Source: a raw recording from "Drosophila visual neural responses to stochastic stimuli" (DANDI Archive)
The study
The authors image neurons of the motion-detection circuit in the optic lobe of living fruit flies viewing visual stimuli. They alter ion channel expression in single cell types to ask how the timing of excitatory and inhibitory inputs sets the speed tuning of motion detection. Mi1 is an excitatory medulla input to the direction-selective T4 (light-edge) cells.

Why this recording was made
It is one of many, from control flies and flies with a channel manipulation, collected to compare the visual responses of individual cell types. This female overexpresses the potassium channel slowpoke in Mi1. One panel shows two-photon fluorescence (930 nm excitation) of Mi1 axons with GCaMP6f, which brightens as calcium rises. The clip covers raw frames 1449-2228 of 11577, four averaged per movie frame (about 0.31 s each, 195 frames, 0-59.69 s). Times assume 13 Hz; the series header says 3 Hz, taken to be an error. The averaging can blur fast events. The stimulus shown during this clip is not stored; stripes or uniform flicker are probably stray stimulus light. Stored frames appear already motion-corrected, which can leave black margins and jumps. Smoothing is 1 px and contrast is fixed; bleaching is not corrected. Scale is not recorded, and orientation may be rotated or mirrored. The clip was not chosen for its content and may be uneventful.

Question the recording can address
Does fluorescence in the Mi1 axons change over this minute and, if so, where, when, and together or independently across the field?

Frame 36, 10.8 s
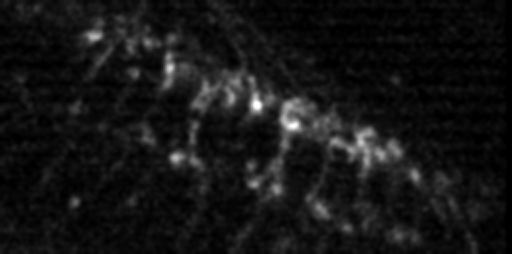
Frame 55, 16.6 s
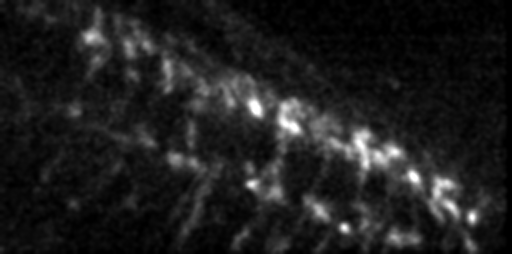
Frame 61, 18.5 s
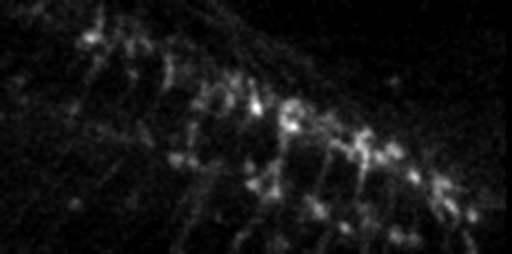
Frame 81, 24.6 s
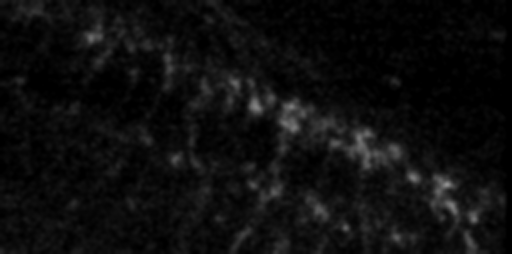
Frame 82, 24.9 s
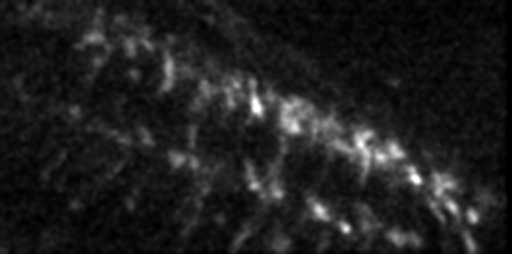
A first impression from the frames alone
Central Mi1 columns gain calcium when flicker stops, just as far-end columns lose it, but only after some flicker phases. The frames show opposite signs in one cell type with one indicator. Central columns brighten or hold at about 9.5, 20.3, 40.0 and most strongly 59.4-59.7 s, while far-end terminals fall. After flicker ends near 29 and 49 s, central columns only fade later, with no rise. An ON cell losing flicker drive should simply fall, so this needs another input. Inference: the steady phase may hold a bright pattern over those points in space. Alternatively, loss of wide-field flicker may release the columns from surround inhibition, giving a rebound that depends on the last light levels. Tilt is unlikely, because both tiers gain together and the outlines persist.

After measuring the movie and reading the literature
Mi1 columns part ways when flicker stops
When the flickering light stopped, Mi1 endings at one end of the field dimmed at once at 6 of 6 stops, while central ones outlasted them by one to two seconds and clearly brightened at only 2 of 6.

What could not be tested comes first: the stimulus record, receptive-field maps and receptor knockdowns are not available, so the cause of this event is open.

What is seen is firm. Mi1 cells are ON neurons, brightening with light. Stray screen light in dark tissue supplies a clock: about 5 s of flicker, then 5 s of steady light. Far-end terminals fell at 6 of 6 flicker ends, with half decay in 0.1-0.3 s; central terminals and their second-tier swellings took 1.0-2.6 s over five complete ends. The gap between the two exceeded all 35 overlapping sham times within flicker, at 6 of 6 ends. The stronger wording, that central columns gain calcium, holds clearly at 2 of 6 (39.2 and 59.15 s). The reported variation between ends is right, but changes of opposite sign also occurred at 2 of 35 sham times, and the largest rise is cut off by the excerpt.

The inference that another input is needed is not established. Central columns follow the measured light during flicker, and dimmer final light went with a larger change: r -0.85, p 0.018 for the 0.7 s window, but 0.15 and 0.04 for two others. Across the field the same sign appeared in 5 of 5 testable movies, significant in 2. A step from dim flicker to steady grey is an ON step, so brightening needs no special input.

Several results go against this simple account. Linear and rectified light models both underpredict the big rises. Following the light does not decide which columns rise: far-left columns follow it and fall, and in rec_15982561 the falling pixels follow it at least as well. That NaChBac fly rose in held-out pixels at 6 of 6 ends without consistently dim light, though it also moves more. The other three testable flies mostly fell; the control could not be tested. Spatially uneven stimuli, gain recovery and release from inhibition all remain.

Could processing have made it? Two-photon imaging shows one optical plane, so plane shifts matter, but both tiers gain together and shifts show no step. Averaging four raw frames blurs timing by about 0.3 s and mixes flicker's last frames with the first steady ones. That could weaken the light models and distort the size of a rise, but not make one region fall as another holds for seconds. Excerpting limits the sample to six ends.

The nearest paper opened, PMC13211874, shows Mi1 transient and plateau responses to light onset and their shaping by inhibitory C2. What remains new is neighbouring columns parting at flicker end. The source paper was not readable. Averages over all 11577 frames, sorted by each column's last stimulus values, would decide.

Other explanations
1. The stimulus differs over space, so the steady phase is locally brighter than flicker for some columns. About 25% as main cause. For: fixed rising and falling zones in rec_15982561 (leave-one-out map r 0.40-0.81). Against: alone it does not give the variation between ends here. Untested without the stimulus file.
2. Release from wide-field inhibition, or gain recovery after contrast adaptation. About 20%. For: both light models underpredict the two big rises; decay lasts 1.0-2.6 s; 6 of 6 ends in one NaChBac fly. Against: rises clearly here at only 2 of 6 ends and is absent as a rule in 3 of 4 other testable flies. Never isolated from rival 1.
3. Motion, tilt or motion-correction error. About 3%. For: rec_15982561 shifts by up to 12 px. Against: here shifts at the ends are mostly below 1.5 px with no step, and both tiers rise together.
4. Stray light leaking into the signal. About 2%. Local background was subtracted and light at the ends is near 1.0 while central F nearly doubles.

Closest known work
Nearest: PMC13211874 (passages opened). Mi1 GCaMP6f axon terminals give a transient then sustained plateau to full-field light onset and return to baseline at offset, with a fast ON and slow OFF filter; silencing GABAergic C2 enlarges the ON peak and slows its decay. Same: Mi1 calcium follows light steps for seconds, with a candidate inhibitory input. Left as new: neighbouring Mi1 columns parting at a flicker-to-steady switch.
PMC6823504 (passages opened): Mi1 voltage and Mi1-surface glutamate filters under full-field binary flicker. Same cell and type of stimulus; no flicker end.
PMC8967382 (passages opened): L1, a main Mi1 input, carries transient contrast and sustained luminance signals; it cites Matulis et al. 2020 for rapid Mi1 contrast adaptation (not opened, a lead only). Differs: lamina cells, no flicker end.

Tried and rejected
Motion or focus: no step at the ends. Noise: the central-far divergence exceeds every sham time; the opposite-sign form does not stand out as clearly (2 of 6 against 2 of 35). Leakage: lag and background tests. Linear and rectified light models: too small for the big rises, and the linear one also misses the falls at 29.2 and 49.1 s. 'Columns that follow light are those that rise': rejected by rec_15982561 and the far-left columns. End time: main result stable for shifts of 0.3 s, rec_15982204 not. Control: a cycle exists, phase ambiguous.

